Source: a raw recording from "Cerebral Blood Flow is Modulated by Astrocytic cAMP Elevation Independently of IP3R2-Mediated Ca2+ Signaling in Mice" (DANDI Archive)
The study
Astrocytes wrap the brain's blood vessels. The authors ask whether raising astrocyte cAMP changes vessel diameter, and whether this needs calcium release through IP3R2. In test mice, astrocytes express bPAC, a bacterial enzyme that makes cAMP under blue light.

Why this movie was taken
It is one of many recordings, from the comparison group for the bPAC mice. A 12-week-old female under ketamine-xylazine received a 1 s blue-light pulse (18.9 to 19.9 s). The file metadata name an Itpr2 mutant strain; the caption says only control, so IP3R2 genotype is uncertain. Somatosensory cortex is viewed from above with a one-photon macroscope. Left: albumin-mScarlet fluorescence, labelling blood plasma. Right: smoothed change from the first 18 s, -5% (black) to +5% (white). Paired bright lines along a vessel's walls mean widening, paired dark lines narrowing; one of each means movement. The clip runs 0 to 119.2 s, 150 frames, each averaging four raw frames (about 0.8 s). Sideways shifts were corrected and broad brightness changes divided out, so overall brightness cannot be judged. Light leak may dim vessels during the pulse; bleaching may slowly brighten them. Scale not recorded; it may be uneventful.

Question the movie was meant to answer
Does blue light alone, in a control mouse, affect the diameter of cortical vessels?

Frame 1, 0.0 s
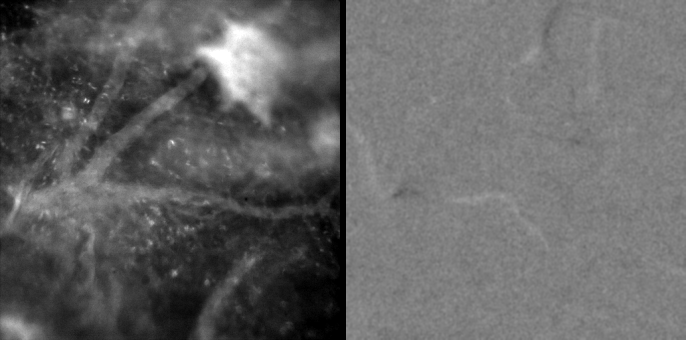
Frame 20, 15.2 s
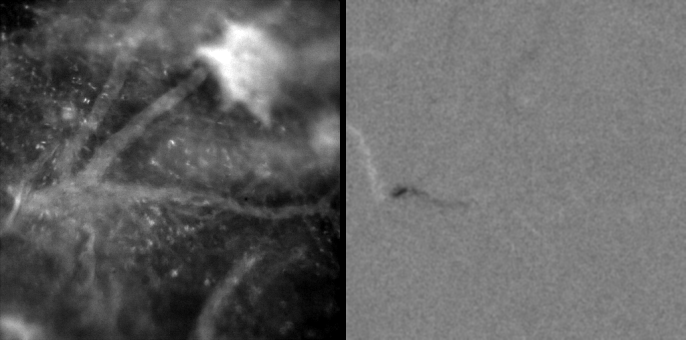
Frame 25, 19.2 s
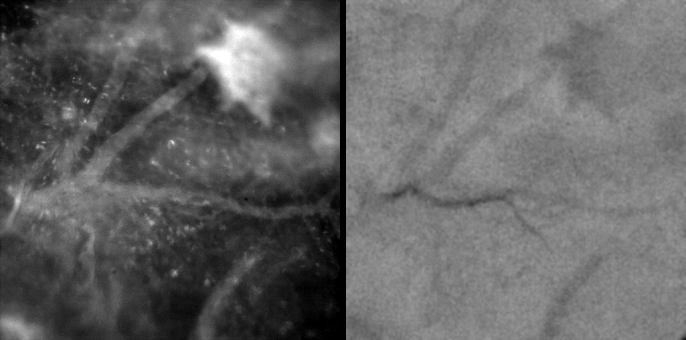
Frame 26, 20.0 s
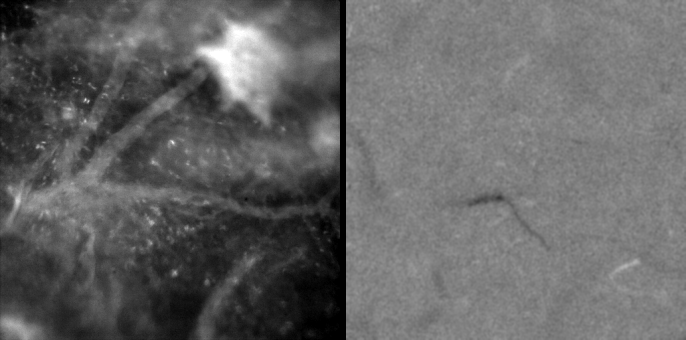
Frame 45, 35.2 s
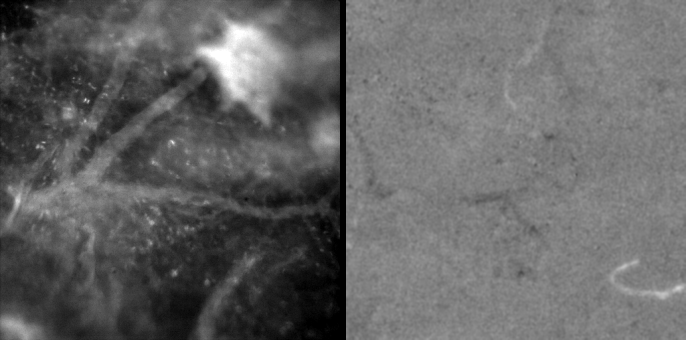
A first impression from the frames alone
Two vessels meeting at one junction trade plasma signal in a see-saw through most of the recording. Seen: when the upper track is plasma-bright, the junction end of the trunk-side vessel is dark (0.0, 15.2, 16.8 s and, per the notes, 105.6-108 s). When the upper track is dark, the junction end is bright (3.2, 9.6 s, weakly around 44-57 s). A late handover fits: the upper track is bright and the junction focus absent at 77.6-81.6 s, then the focus is bright and the upper track near baseline at 84.8 s. At 23.2-27.2 s, just after the pulse, the upper track and the junction stub are dark together. Established: red cells exclude albumin and can divide unevenly at junctions. Inference: streams with different red-cell content compete for a shared vessel, and the dominant stream switches spontaneously. The notes treat the paired episodes at 14-20 and 105.6-108 s, but not a coupling lasting the whole movie.

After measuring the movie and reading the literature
Two forking brain vessels sometimes swap plasma signal
At one vessel fork in one anaesthetised mouse, two small vessels sometimes changed plasma brightness in opposite directions, strongly in two complete episodes, but for about 45 seconds mid-recording they rose and fell together instead.

What could not be tested comes first. Red cells, flow speed and lumen width were not measurable, and the parent vessel was not resolved. The raw unaveraged frames were not available. Everything concerns one fork in one mouse.

At the left of the field a short vessel runs up and away from a junction while another leaves it to the right and later splits into two twigs. Red cells exclude the plasma label, so a dimmer lumen suggests more red cells. The first reader thought the two limbs trade signal for most of the movie.

The trade is real but intermittent. In two complete episodes (14.4-19.2 and 105.6-107.2 s) the upper limb brightens by 1.3-1.7% while the stub darkens by about 3%, without wall pairs or image shift. Detrended correlation is -0.58 overall against -0.17 to +0.18 for unconnected vessels, and -0.45 at 66-104 s. But only 3 of 8 windows are strongly antiphase; 2 of 8 are in phase, within 21-66 s, and in 10 of 19 upper-bright frames the stub is not dark. Without the two episodes the correlation is +0.14 undetrended or -0.21 detrended. So the claim of a coupling through most of the recording fails.

Direction is the new evidence. The dark stretch slides right in 2 of 2 episodes, clearing from the stub first. In the upper limb the junction end leads the far end by about 0.25 s (95% 0.08-0.41 s), in 15 of 15 fast changes and after removing the stub signal. These lags are below one frame, and the trunk lag is not monotone at 21-66 s. Both limbs therefore appear to carry blood away from the junction, which favours a fork with two daughters over streams competing for a shared drain. My best reading, inferred, is that the red-cell share of each daughter shifts now and then, while parent content moves both together. A travelling narrowing of an unresolved vessel remains the main rival. Which limb changes first is inconsistent.

Blue light did not start it: the first episode begins 4.5 s before the pulse, the second comes 86 s after. The first ends at the pulse, once, in contaminated frames.

None of five other movies shows a clear two-limb trade, though the scan finds the main case; chance pairs also score high, so this is weak.

The source paper was unavailable; the record concerns vessel diameter. The nearest paper opened treats red-cell splitting at divergent mouse cortical forks, averaged over time. Models and channel studies describe or cite fluctuating splits. What may be new is only this example: seconds-long opposite change in two daughters seen with plasma label alone.

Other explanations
1. Converging feeders competing for a shared trunk (the reader's): 0.1. For: a stalling feeder would give opposite signs. Against: the junction end of the upper limb leads in 15 of 15 fast changes.
2. Diameter change, i.e. stub narrows and diverted flow or pressure widens the upper limb: 0.2. For: the vessels are barely resolved, so narrowing can give one dark line; cannot be excluded here. Against: the dark segment detaches from the stub and moves on with a clearing trailing edge into both twigs, though a travelling constriction would mimic this.
3. Red-cell aggregate or temporary plug at the fork as sole cause: 0.1. For: abrupt onset. Against or untested: no plug is visible. It could also trigger the leading explanation.
4. Artefact of shift, focus or brightness normalisation: 0.05. Against: shift at most 0.02 px, effect survives local background subtraction and detrending choice, control vessels flat.
5. Blue pulse as cause: unlikely; event 1 begins 4.5 s before it, event 2 comes 86 s after. Event 1 does end at the pulse and in-phase behaviour follows, but n = 1 and light leak contaminates those frames.

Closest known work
NEAREST: PMC6750893 (opened, passages): in vivo data and simulations of mouse cortex; phase separation at divergent capillary forks. It analysed the time-averaged flow field and says knowledge of temporal fluctuation is limited. Same: divergent cortical fork and red-cell split. Left as new here: a seconds-long opposite change in two daughters of one fork, seen with plasma label alone; the mechanism is not new.
PMC6941945 (opened, passages): partitioning in a microchannel network; cites Balogh and Bagchi for simulated oscillation between classical and reverse partitioning over time. Same: mechanism. Differs: in vitro.
PMC13351919 (opened, passages): in vivo red-cell lingering at forks, altered partitioning, voids. Same: live forks. Differs: single-cell scale; haematocrit not quantified.
PMC9270315 (opened, passages): model of self-sustained oscillation in a three-node network; cites Kimura 1996, Kiani 1994 and Forouzan 2012 (cited works, not opened). Differs: theory.
PMC9606131 (opened, passages): albumin-fusion plasma label; red cells appear as black stripes. Supports dark as red cells.
PMC10487464 (opened, passages): Alb-mScarlet macroscope imaging through thinned skull; diameter and vasomotion in the passages seen.
PMC6277127, PMC7571285, PMC5114676: listing only, not opened.

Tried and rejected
A constant see-saw: rejected, the sign flips at 21-66 s. First stub ROI mixed the junction end with the stub and diluted r to -0.23; corrected in a check. Skeleton scan of the other movies merged the two limbs and missed the main case; its negative was discarded and replaced by the block scan. Image shift as cause: rejected. Leakage of stub signal as the cause of the upper-limb lag: rejected by regression. Which limb leads the other: unstable (+0.30, 1.79, -0.45, -0.05 s by window), no claim. Unconnected vessels (loop, top right) also show lag gradients, as flowing vessels may, so lag gradients are not specific to this fork. Undetrended pre-pulse correlations rest on 17-24 frames and are descriptive.
Averaging: the clip averages four raw frames and was resized, so upper-limb lags are sub-frame interpolations and fast red-cell detail is lost. Averaging cannot create opposite signs in two places. Division by broad brightness could leave a faint opposite halo, but local subtraction removes that. The -5/+5% map is relative to the first 18 s, which contains part of event 1, so absolute bright or dark levels are shifted; correlations are not. The excerpt begins during a possible episode.

